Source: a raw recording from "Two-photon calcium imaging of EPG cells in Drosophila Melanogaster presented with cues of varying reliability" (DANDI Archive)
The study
The authors image EPG neurons, the head-direction (compass) cells of the Drosophila central complex, in head-fixed flies walking on an air-supported ball, and ask how cue reliability shapes the head-direction signal and how cues are combined and learned. EPG axons tile the protocerebral bridge, a row of glomeruli in which each half maps the full circle of directions.

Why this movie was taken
It is one of many recordings across flies and cue conditions, not chosen for what it shows. Adult female (fly 30, 60D05/GCaMP7f); a bright stripe is the only cue, in closed loop (it moves with the fly's turns), after a block pairing stripe and wind. GCaMP7f brightens with calcium. The bridge runs across the frame. Top: fluorescence, mean of 12 planes. Bottom: rise above each pixel's 20th percentile in this clip, more smoothed; leftover brain movement also shows there. 183 frames over 59.47 s (about 0.33 s apart), each averaging 3 volumes; motion-corrected, rotated 90 degrees, possibly mirrored; scale not recorded. Recorded cumulative heading (degrees): 0 at 0 s, 27 at 4.5 s, -31 at 12 s, 39 at 21 s, -41 at 24 s, -67 at 31.5 s, -27 at 37.5 s, -10 at 49.5 s, -48 at 58.5 s.

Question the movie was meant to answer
Where along the bridge is EPG calcium activity over time, and does it change as the fly turns?

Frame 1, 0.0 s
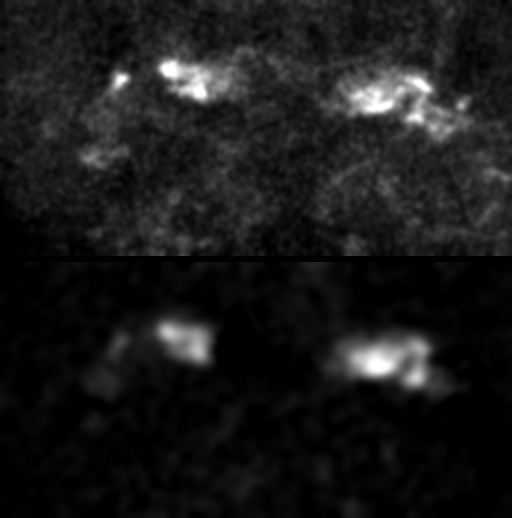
EPG neurons are the fly's compass cells. Each has dendrites in one wedge of the ellipsoid body ring and sends an axon to one glomerulus of the protocerebral bridge. Because each half of the bridge maps the whole circle, other work finds that a single bump of activity on the ring appears as two matched bumps, one per half. Recurrent excitation and broad inhibition (through Δ7 cells in the bridge) are thought to sustain one bump. PEN neurons push it around as the fly turns, and visual ring neurons tie it to landmarks through plastic inhibitory synapses. Here the stripe is the only cue, after pairing with wind, so the test is whether the paired bumps move together as the fly's heading changes.

At the start, the EPG population already holds this two-bump state: GCaMP7f reports high calcium in one group of neighbouring glomeruli in each half, with the midline between them quiet. The activity in one half is broader and stronger, spreading toward its lateral arm. Weaker rises in the other half's lateral arm probably mark the bump's flank. Toward the midline, part of the raw signal in the weaker half disappears in the rise map, so it is probably resting fluorescence rather than current firing. One frame cannot say which heading this position encodes.

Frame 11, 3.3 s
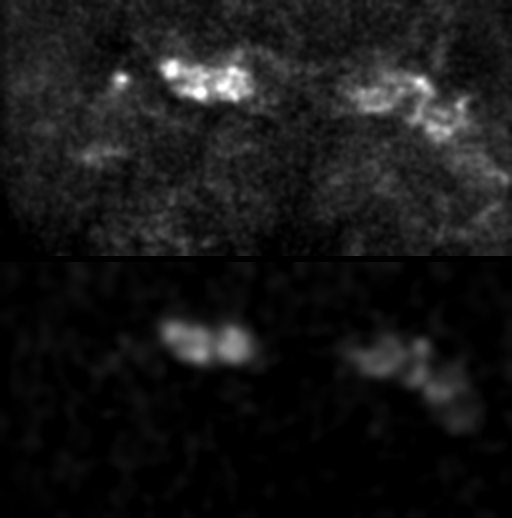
The compass bump holds its place for about 3 s, then steps along the bridge within roughly 0.3 s. During the hold, the same EPG glomeruli stay active in both halves, while their brightness fluctuates without a consistent shift. Then, in the previously weaker half, a glomerulus nearer the midline switches on beside the active pair. In the other half, the medial glomeruli dim and calcium rises farther out along the lateral arm.

Both bumps therefore move the same way along the bridge, as expected if each half repeats the same circular map and both read out one bump on the ring. Recorded heading falls only slightly just before the step, from 4 degrees at 1.5 s to -6 at 3.0 s, so a small negative turn is a possible cause, with PEN input and the moving stripe probably pushing together; this clip cannot separate them. The old glomeruli are still lit, probably because the bump spans neighbours and GCaMP7f decays slowly.

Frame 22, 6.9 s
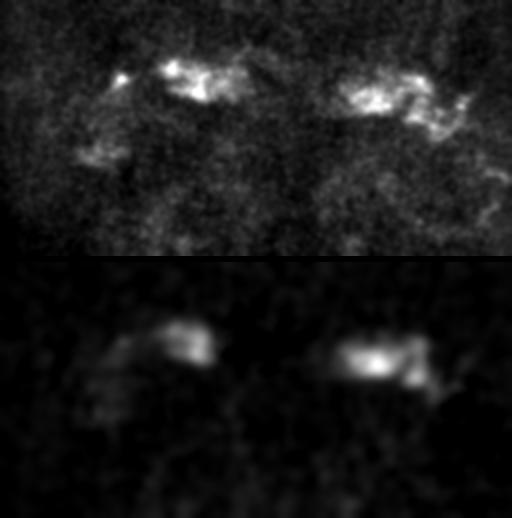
The compass bump quickly reverses its earlier step, then hovers near its starting position. Within about 0.6 s, EPG calcium falls in the glomerulus nearer the midline that had just switched on, and in the opposite half's lateral arm, while that half's medial glomeruli brighten. The paired bumps thus move back the same way along the bridge, which again supports one ring bump read out twice.

Activity then wavers: the medial glomerulus partly re-brightens at 4.6 s and more at 5.9 s but is near baseline at 4.9 and 6.9 s. A faint rise in the outer arm of that half at 5.2 and 6.9 s may be the bump's flank, or leftover brain movement.

Heading climbs from -6 degrees at 3.0 s to 27 at 4.5 s, so the return probably follows a positive turn. Step and return together suggest that movement toward the midline in this half goes with negative turns. The partial re-brightening near 5.9 s agrees, since heading is back to 7 degrees at 6.0 s. The final lean at 6.9 s falls between heading samples.

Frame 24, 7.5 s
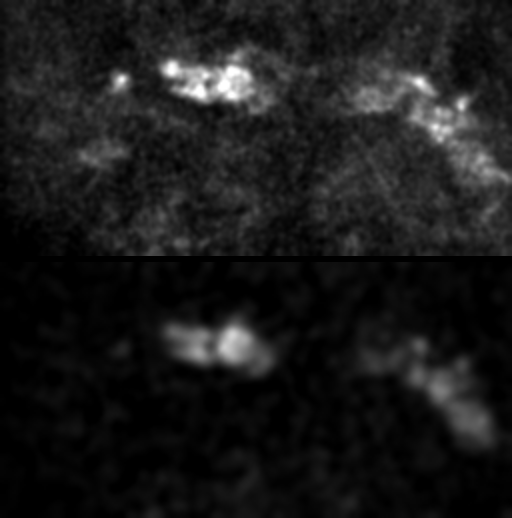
The compass bump makes its clearest move so far, travelling along the bridge in the same direction as the step at 3.3 s but farther. EPG calcium rises in the medial glomerulus of one half until it outshines its still-active lateral neighbours, with a weaker rise closer to the midline. In the other half the strong medial activity collapses while the lateral arm lights up progressively outward. At 7.2 s old and new glomeruli are active together, so activity seems to pass between neighbours rather than jump. PEN drive probably excites the leading side while broad inhibition silences the trailing side; residual calcium may prolong the overlap.

The faint outer-arm rise in the first half also disappears, as expected if it was the bump's trailing flank.

Heading drops from 7 degrees at 6.0 s to -20 at 7.5 s, so this move probably accompanies a negative turn, as the smaller step at 3.3 s seemed to. The turn's exact timing within these 1.5 s is not resolved.

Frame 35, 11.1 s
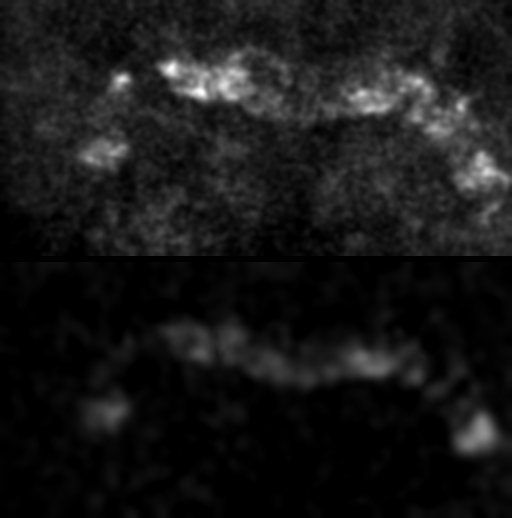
The EPG compass swings back, returns, then spreads for a moment into a weaker, broader pattern. By 8.2 s the move seen at 7.5 s has reversed: calcium again favours the lateral pair in one half and the medial glomeruli in the other. It stays near there at 8.8 s, then both bumps travel forward again from 9.1 to 10.5 s, more slowly and farther, until one half is active near the midline and the other at its outer arm.

The opposite outer arm also lights at 10.5 s, far from that half's main bump. This fits a circular map: activity leaving a half's medial end re-enters at its lateral end. At 11.1 s both outer arms, the midline glomeruli and the other half's medial glomeruli are active together, while the older peaks dim. The bump may be touching the seam, but the glomeruli between the outer arm and the medial ones are dim, so two competing positions, or a quick switch within the averaged frame, fit at least as well as a smooth crossing.

Heading changes little here, from -20 degrees at 7.5 s through -18 at 9.0 s to -11 at 10.5 s, while the bump goes back and then forward by about two glomeruli. Heading alone does not explain this path, unless brief turns fell between samples.

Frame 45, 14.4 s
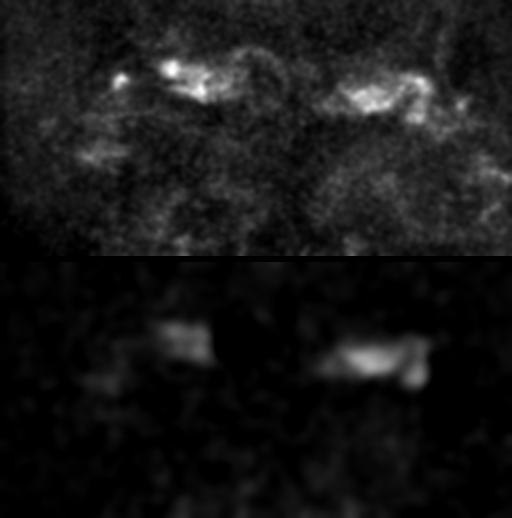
The EPG compass first settles at its forward position, touching the seam of the circular map, then slides back to roughly where it began. By 11.8 s the glomeruli near the midline in one half and the outer arm in the other dominate, and they hold at 12.1 s. The first half's own outer arm is also clearly lit at both times, as expected if the bump's leading flank wraps around the map, but the main peak does not go past this point. Both bumps then retreat together: at 12.7 s calcium shifts laterally in the first half and moves in from the outer arm in the other. By 13.7 s the original lateral pair and opposite medial glomeruli are lit, brighter and more compact, and they stay so at 14.4 s. The ordered passage through neighbours suggests PEN drive shifting one ring bump, with inhibition silencing the trailing side.

Heading reaches -31 degrees at 12.0 s and is back to 2 at 13.5 s, so forward appears to mean negative heading. The shift of perhaps two or three glomeruli (about 45 degrees each in other work, PMC5440168) is larger than the turn, so the bump may move more than degree for degree, or partly drift.

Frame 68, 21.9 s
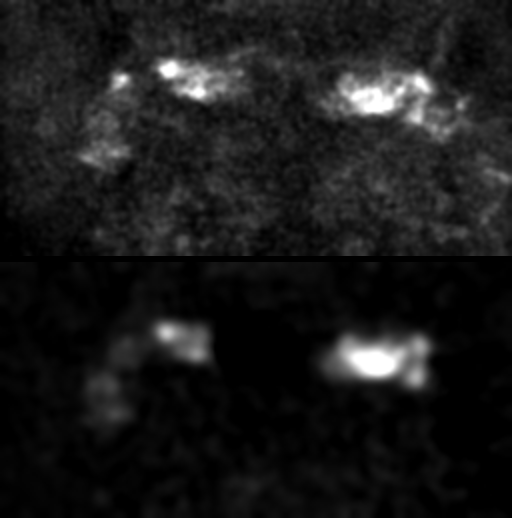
The EPG compass now holds one position and strengthens, after the back-and-forth of the first 14 s. The same lateral pair in one half and medial glomeruli in the other stay active throughout, with no forward excursion. Calcium climbs most in the medial glomeruli of the stronger half, chiefly from about 16.3 to 18 s, and then stays near the top of the measurable range. In the weaker half, the pair's medial member nearly goes silent from 17.3 to 18 s and dips again near 20.6 to 20.9 s, while a faint rise persists down the outer arm. That arm is probably the bump's flank, so the bump leans slightly backward.

Recurrent excitation plus broad inhibition can hold such a bump. Its growth probably reflects stronger drive: in other work the EPG bump is larger when the fly rotates faster (PMC9729112).

The fly turns steadily through this stretch, from 2 degrees at 15.0 s through 18, 28 and 36 to 39 at 21.0 s. The backward lean has the right sign for forward meaning negative heading, but it is less than about one glomerulus, so the bump follows this slow positive turn only weakly.

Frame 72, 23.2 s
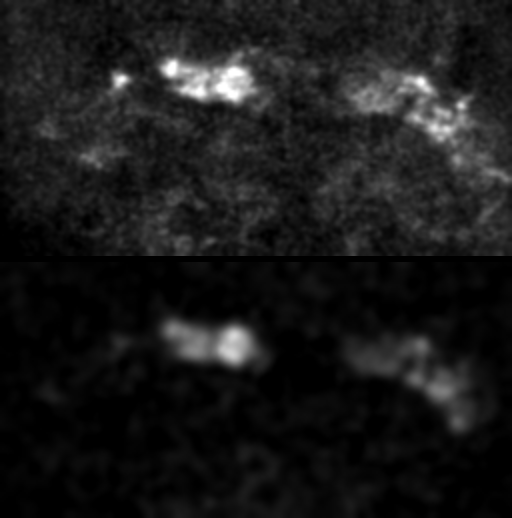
The EPG compass breaks its long hold and sweeps forward along the bridge, as at 7.5 s. The paired bumps stay put until about 22.5 s, when the weight within the first half's lateral pair has begun to tip toward the midline. By 22.9 s calcium has fallen sharply in the other half's strong medial glomeruli and appears faintly farther out on its arm, as a glomerulus nearer the midline starts to light in the first half. By 23.2 s that glomerulus is the brightest, and activity reaches farther down the opposite arm. The first half's faint outer arm fades too, supporting its reading as the trailing flank.

Recorded heading goes from 39 degrees at 21.0 s to 5 at 22.5 s and -41 at 24.0 s, so this is the best support yet that forward means negative heading. The fly has already turned 34 degrees by 22.5 s, when the bump has scarcely moved, so the compass signal trails the turn, by a lag that includes the response of GCaMP7f. PEN drive and the moving stripe probably act together, while inhibition silences the trailing side.

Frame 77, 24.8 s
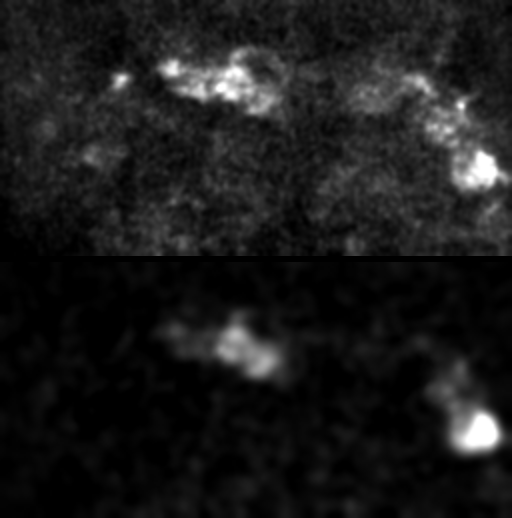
The EPG compass pauses partway through its sweep, then completes it and consolidates at a more forward position. From 23.2 to about 23.9 s the bumps barely advance, and the first half's lateral pair even regains some weight. At 24.2 s calcium begins to spread toward the midline in that half and down the opposite arm. By 24.8 s the outer-arm glomerulus is the brightest in the bridge, the first half's two most medial active glomeruli lead, and the trailing ones in both halves have faded. Winner-take-all competition probably sharpens the bump here: recurrent excitation amplifies the new site while broad inhibition silences the old.

The two halves differ in strength, perhaps because separate EPG cells, with unequal GCaMP7f levels or inputs, supply each.

The first half's outer arm stays dark, so the bump has not crossed the seam. Heading was already -41 degrees at 24.0 s and changes only to -46 by 25.5 s, so most of this late step looks like the compass catching up with a turn already made; forward meaning negative heading still fits.

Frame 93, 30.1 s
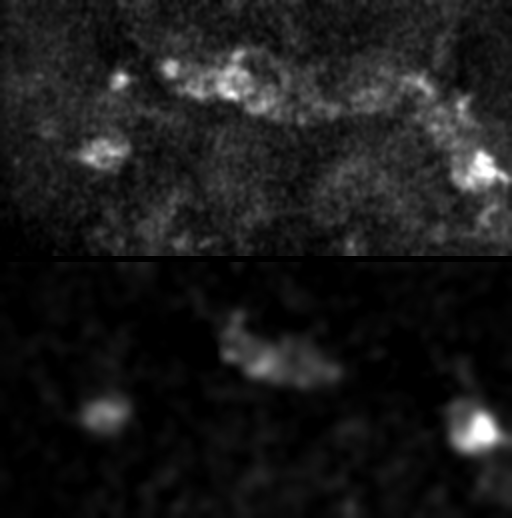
The EPG compass wavers around its forward position, then pushes further forward until it reaches the seam of the circular map. By 26.5 s it has slipped back: calcium drops in the outer-arm glomerulus and rises in its medial neighbours, while the first half's lateral glomeruli regain weight. It advances again by 27.4 to 28.4 s, when the first half's outer arm lights for under a second, and retreats again at 29.1 to 29.4 s. At 30.1 s activity spreads toward and perhaps across the midline, and the first half's outer arm lights clearly again.

The lateral pair beside that arm is now nearly silent, so the arm is probably the bump's leading flank, re-entering where the map wraps, rather than a trailing one.

The wavering happens while recorded heading is nearly constant: -46 degrees at 25.5 and 27.0 s, -48 at 28.5 s. It may be network noise, or small turns between samples. Heading then reaches -53 at 30.0 s, and the return to the seam again fits forward meaning negative heading.

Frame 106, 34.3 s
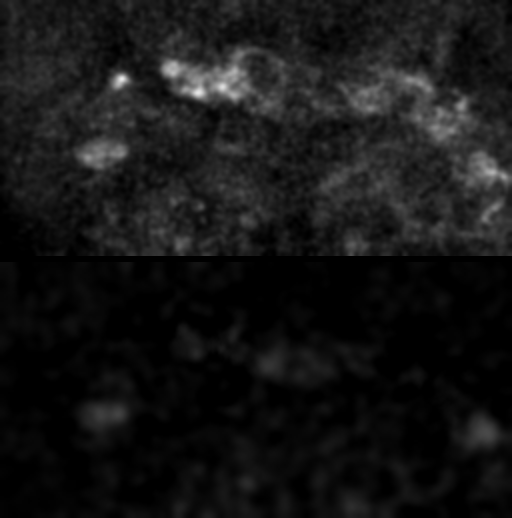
The EPG bump holds at the seam of the circular map, then collapses where it stands. Until 32.0 s calcium stays high in the glomeruli around the midline and in both outer arms; the first half's arm peaks at 31.4 s, as heading reaches -67 degrees at 31.5 s. This strengthens the partial-crossing reading and forward meaning negative heading. By 33.0 s heading is back to -49 and the bump has slipped back slightly: that arm nearly goes silent and activity near the midline contracts into the first half.

By 33.7 s calcium has dropped sharply in the opposite outer arm and near the midline, and all sites are weak at 34.3 s. The first half's lateral pair and the opposite arm's inner glomeruli, darkest while the bump was strong, brighten back only to their usual resting fluorescence. That is what release from broad inhibition would look like, and it argues against a rival peak or a focus shift.

EPG drive has therefore probably fallen. The fly is not turning: heading is -49 degrees at both 33.0 and 34.5 s. In other work the EPG bump shrinks at low rotational speed (PMC9729112), so a pause in movement is plausible, though forward walking is not recorded.

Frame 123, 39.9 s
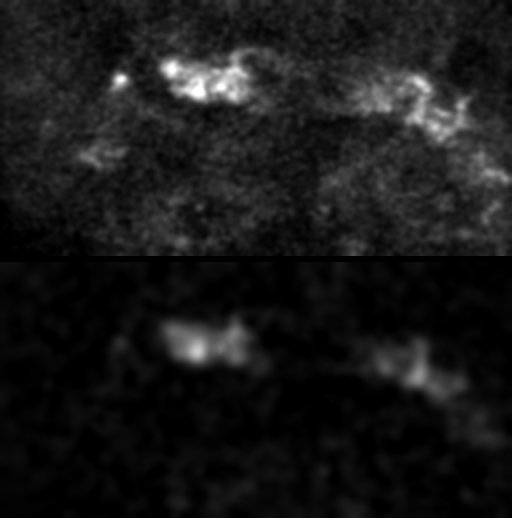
The EPG network stays nearly silent for about two more seconds, then re-forms its bump. Through 36.3 s only faint calcium remains near the midline and in the outer arms, with no rival peak, which favours a loss of drive over competition. At 36.6 s activity relights just short of where it had faded: the second half's outer arm and the first half's glomeruli toward the midline. By 36.9 and 37.3 s it slides back through neighbours, until the first half's lateral pair and the brighter glomerulus beside it are active along with the opposite lateral arm. The bump therefore seems to reappear near its old place and then travel.

Heading stays at -48 degrees at 36.0 s and moves to -27 at 37.5 s, so the bump returns as the fly starts turning, and its backward slide fits forward meaning negative heading. Renewed movement could restore the drive, with recurrent excitation rebuilding the bump.

Both bumps lean forward again at 37.6 to 39.2 s, toward the midline in one half and the outer arm in the other, then step back by 39.9 s. Heading is -27 at both 37.5 and 39.0 s, so this wobble has no recorded turn to match it.

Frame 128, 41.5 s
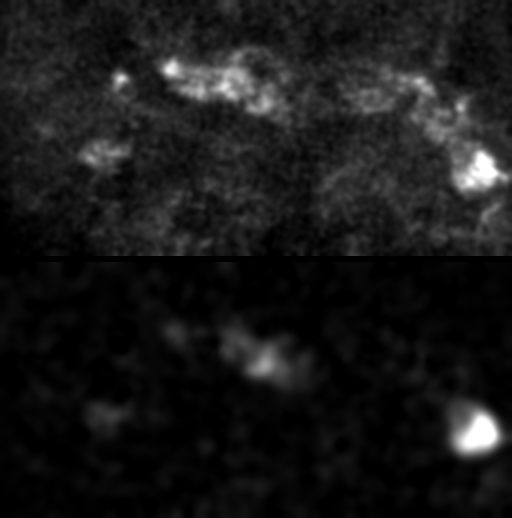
The EPG compass leans briefly backward, then sweeps forward almost to the seam within about a second. At 40.2 to 40.5 s calcium favours the first half's lateral glomeruli and the other half's medial ones. By 40.8 s the opposite outer arm lights while its medial glomeruli dim, and at 41.2 s old and new sites are active together. By 41.5 s that arm is intensely bright, its former glomeruli are near baseline, and the first half's peak has moved toward the midline.

The overlap suggests PEN drive passing activity between neighbours, with inhibition then silencing the trailing side. The old glomeruli fade largely within 0.7 s, so slow GCaMP7f decay alone probably does not explain longer overlaps seen earlier.

The arm far outshines its partner, so the halves do not scale equally. A faint rise in the first half's outer arm may be the leading flank at the seam. Heading is -27 degrees at 39.0 s, -28 at 40.5 s and -40 at 42.0 s, so the forward sweep fits a negative turn, though the bump moves much farther than 12 degrees; the backward lean just before it matches no recorded turn.

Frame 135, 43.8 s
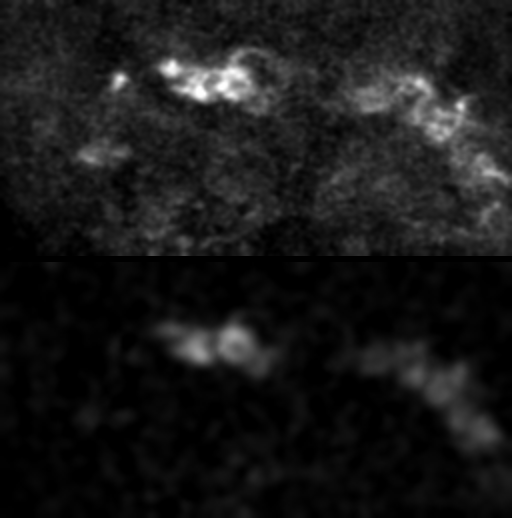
The EPG compass holds near the seam for about a second, then slides backward, and its bump broadens in one half. Through 42.5 s the second half's outer-arm glomerulus stays intensely active, while the first half's faint outer-arm rise fades by 42.2 s. That arm was probably the leading flank, so its loss suggests a slight retreat before the main move.

By 43.1 s calcium has dropped sharply in the bright arm and risen in its inner neighbour, as the first half's peak shifts laterally. At 43.8 s the first half's lateral pair is clearly lit, whereas weak activity spans the second half from its medial glomeruli to the outer arm. PEN drive probably moves the bump back. The breadth could reflect slow GCaMP7f decay and averaging during movement, or weaker inhibition.

The first half brightens as the second dims, so overall loss of drive is unlikely. Heading goes from -40 degrees at 42.0 s to -25 at 43.5 s, so this retreat fits a turn toward less negative heading.

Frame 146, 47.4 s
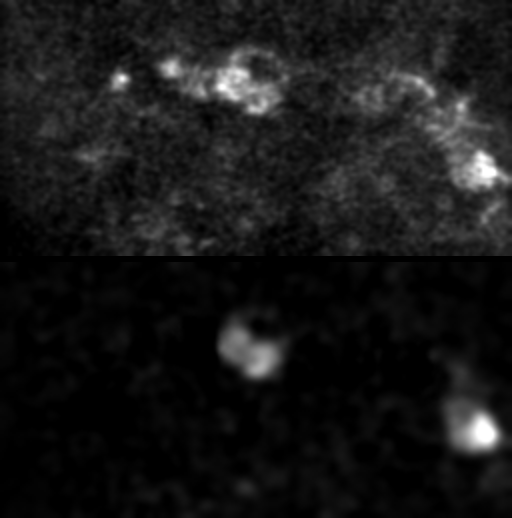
The EPG compass finishes its backward slide, drifts forward as a broad bump, then tightens near its forward position. At 44.4 s calcium favours the first half's lateral pair and the other half's more medial glomeruli, with its outer arm nearly silent. By 45.7 s activity has shifted toward the midline in the first half and into the opposite outer arm. It wavers back at 46.7 s, with several neighbours in each half dimly active.

By 47.4 s the outer-arm glomerulus is intensely bright, the first half keeps only two medial glomeruli, and the trailing sites are near baseline. Activity summed over the bridge hardly changes, so calcium is mostly redistributed rather than gained, and that outer-arm glomerulus is always the brightest when the bump reaches it. Broad inhibition clearing the trailing sites explains this more simply than a surge of excitation.

The breadth lasted about three seconds, so slow GCaMP7f decay alone looks unlikely; weaker inhibition or rapid small swings remain possible. The first half's outer arm stays dark, so the seam is not crossed. Heading is flat, at -25 to -27 degrees from 43.5 to 46.5 s, so the forward move has no recorded turn to explain it.

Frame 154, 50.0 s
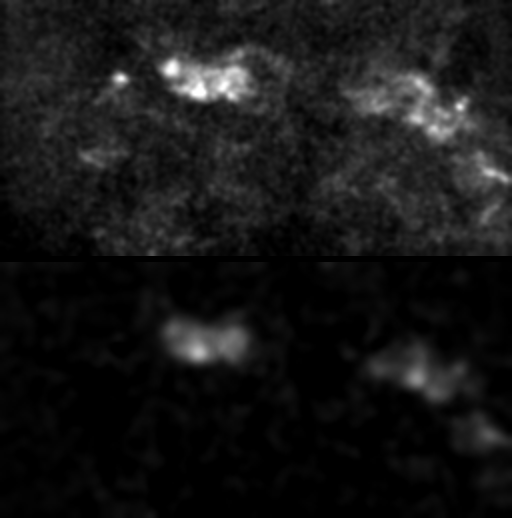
The EPG compass holds its compact forward bump for about 1.6 s, then swings back along the bridge within a second. Through 49.0 s the second half's outer-arm glomerulus and the first half's two medial glomeruli dominate. A partial shift of calcium to the arm's inner neighbour at 48.4 s reverses by 48.7 s, probably a small wobble. By 49.7 s activity reaches laterally in the first half and back up the other arm while the old peaks persist. By 50.0 s the first half's most medial active glomerulus is near baseline, its lateral pair is lit, and the outer arm is dim.

Heading is -10 degrees at 49.5 s, so this retreat fits forward meaning negative heading, probably with PEN drive and the stripe acting together. The still-forward bump at 49.0 s could mean a fast turn or a lagging compass.

The bump broadens and weakens just as it moves, which favours rapid movement, blurred by averaging and residual calcium, for this episode; weaker drive or inhibition remains possible.

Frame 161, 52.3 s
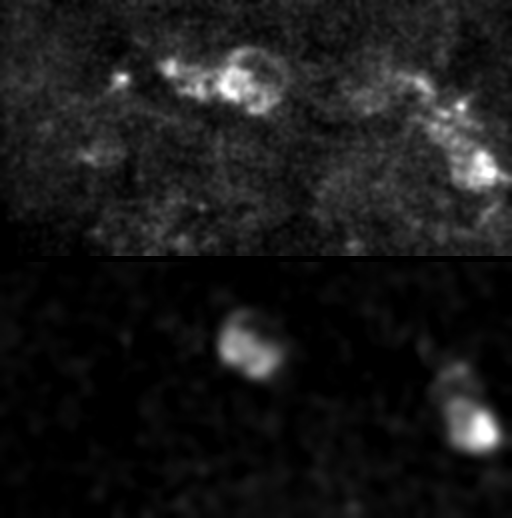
The EPG compass drifts forward as a broad bump for about two seconds, then tightens at its familiar forward position. By 50.6 s calcium has shifted from the second half's medial glomeruli to its outer arm, and from the first half's lateral glomeruli toward the midline. Both lean back slightly at 51.0 to 51.6 s, when the outer arm dims, and move forward again at 52.0 s. By 52.3 s the outer-arm glomerulus is intense, the first half keeps only its two medial glomeruli, and the trailing sites are nearly silent.

This repeats the sequence before 47.4 s. Activity summed over the bridge again stays about the same, so broad inhibition clearing the trailing sites explains the tightening better than a surge of drive. The bump stayed broad while barely moving, so the blur from rapid movement I favoured at 50.0 s explains this stretch poorly; weaker inhibition or small fast swings fit better.

Heading is -12 degrees at 51.0 s and -31 at 52.5 s, so the forward move now fits a negative turn of about 19 degrees, and forward again means negative heading.

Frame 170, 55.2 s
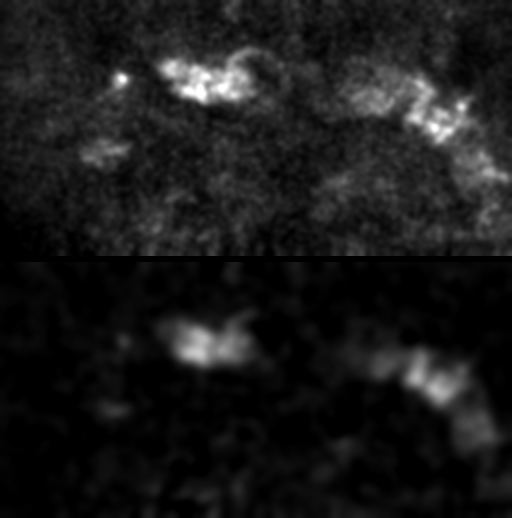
The EPG compass holds its compact forward bump for about two seconds, then swings back along the bridge within roughly one. Through 54.2 s the second half's outer-arm glomerulus and the first half's two medial glomeruli dominate. At 53.3 s both dim briefly and the first half's outer arm rises faintly, lasting to 53.6 s. This is probably the bump's leading flank touching the seam, without a crossing; the dip could be a small swing or brain movement.

By 54.9 s calcium has collapsed in the bright outer arm and spread to its inner neighbours, as the first half's peak shifts laterally. By 55.2 s the second half's activity reaches its medial glomeruli, with the outer arm only dimly lit. PEN drive probably moves the bump, and the sudden broadening as it moves again favours motion blur plus residual calcium here.

Heading is -35 degrees at 54.0 s and -23 at 55.5 s, so the retreat fits forward meaning negative heading, although the bump moves farther than this 12-degree turn.

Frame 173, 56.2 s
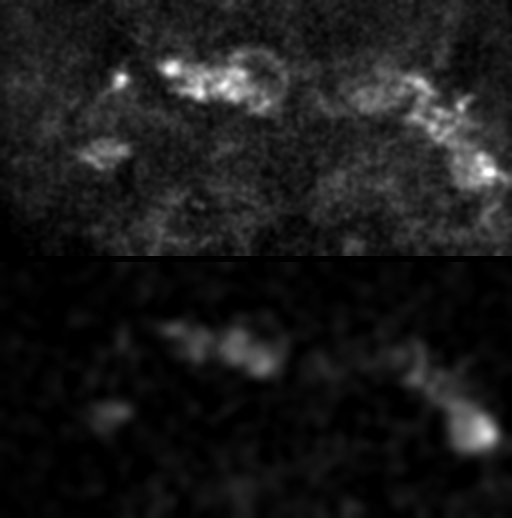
The EPG compass finishes its backward swing, weakens, then returns to its forward position within about 0.7 s. At 55.5 s calcium favours the first half's lateral glomeruli and spreads toward the midline in the other half, whose outer arm dims. The first half's outer arm also rises, probably as the bump's rear flank wrapping around the map. By 55.9 s the backward sites are fading while the second half's outer arm relights. At 56.2 s that arm dominates, and the first half's peak has moved toward the midline.

The arm's inner neighbour keeps dimming throughout instead of brightening in turn. This looks less like an orderly PEN-driven passage between neighbours than a weakened bump giving way to a competing site, though a turn faster than the averaging would look similar. The faint activity still in the lateral sites and the first half's outer arm may be residual calcium.

Heading is -23 degrees at 55.5 s, which fits the backward position. Any turn that brought the bump forward again by 56.2 s falls before the next sample and cannot be checked here.

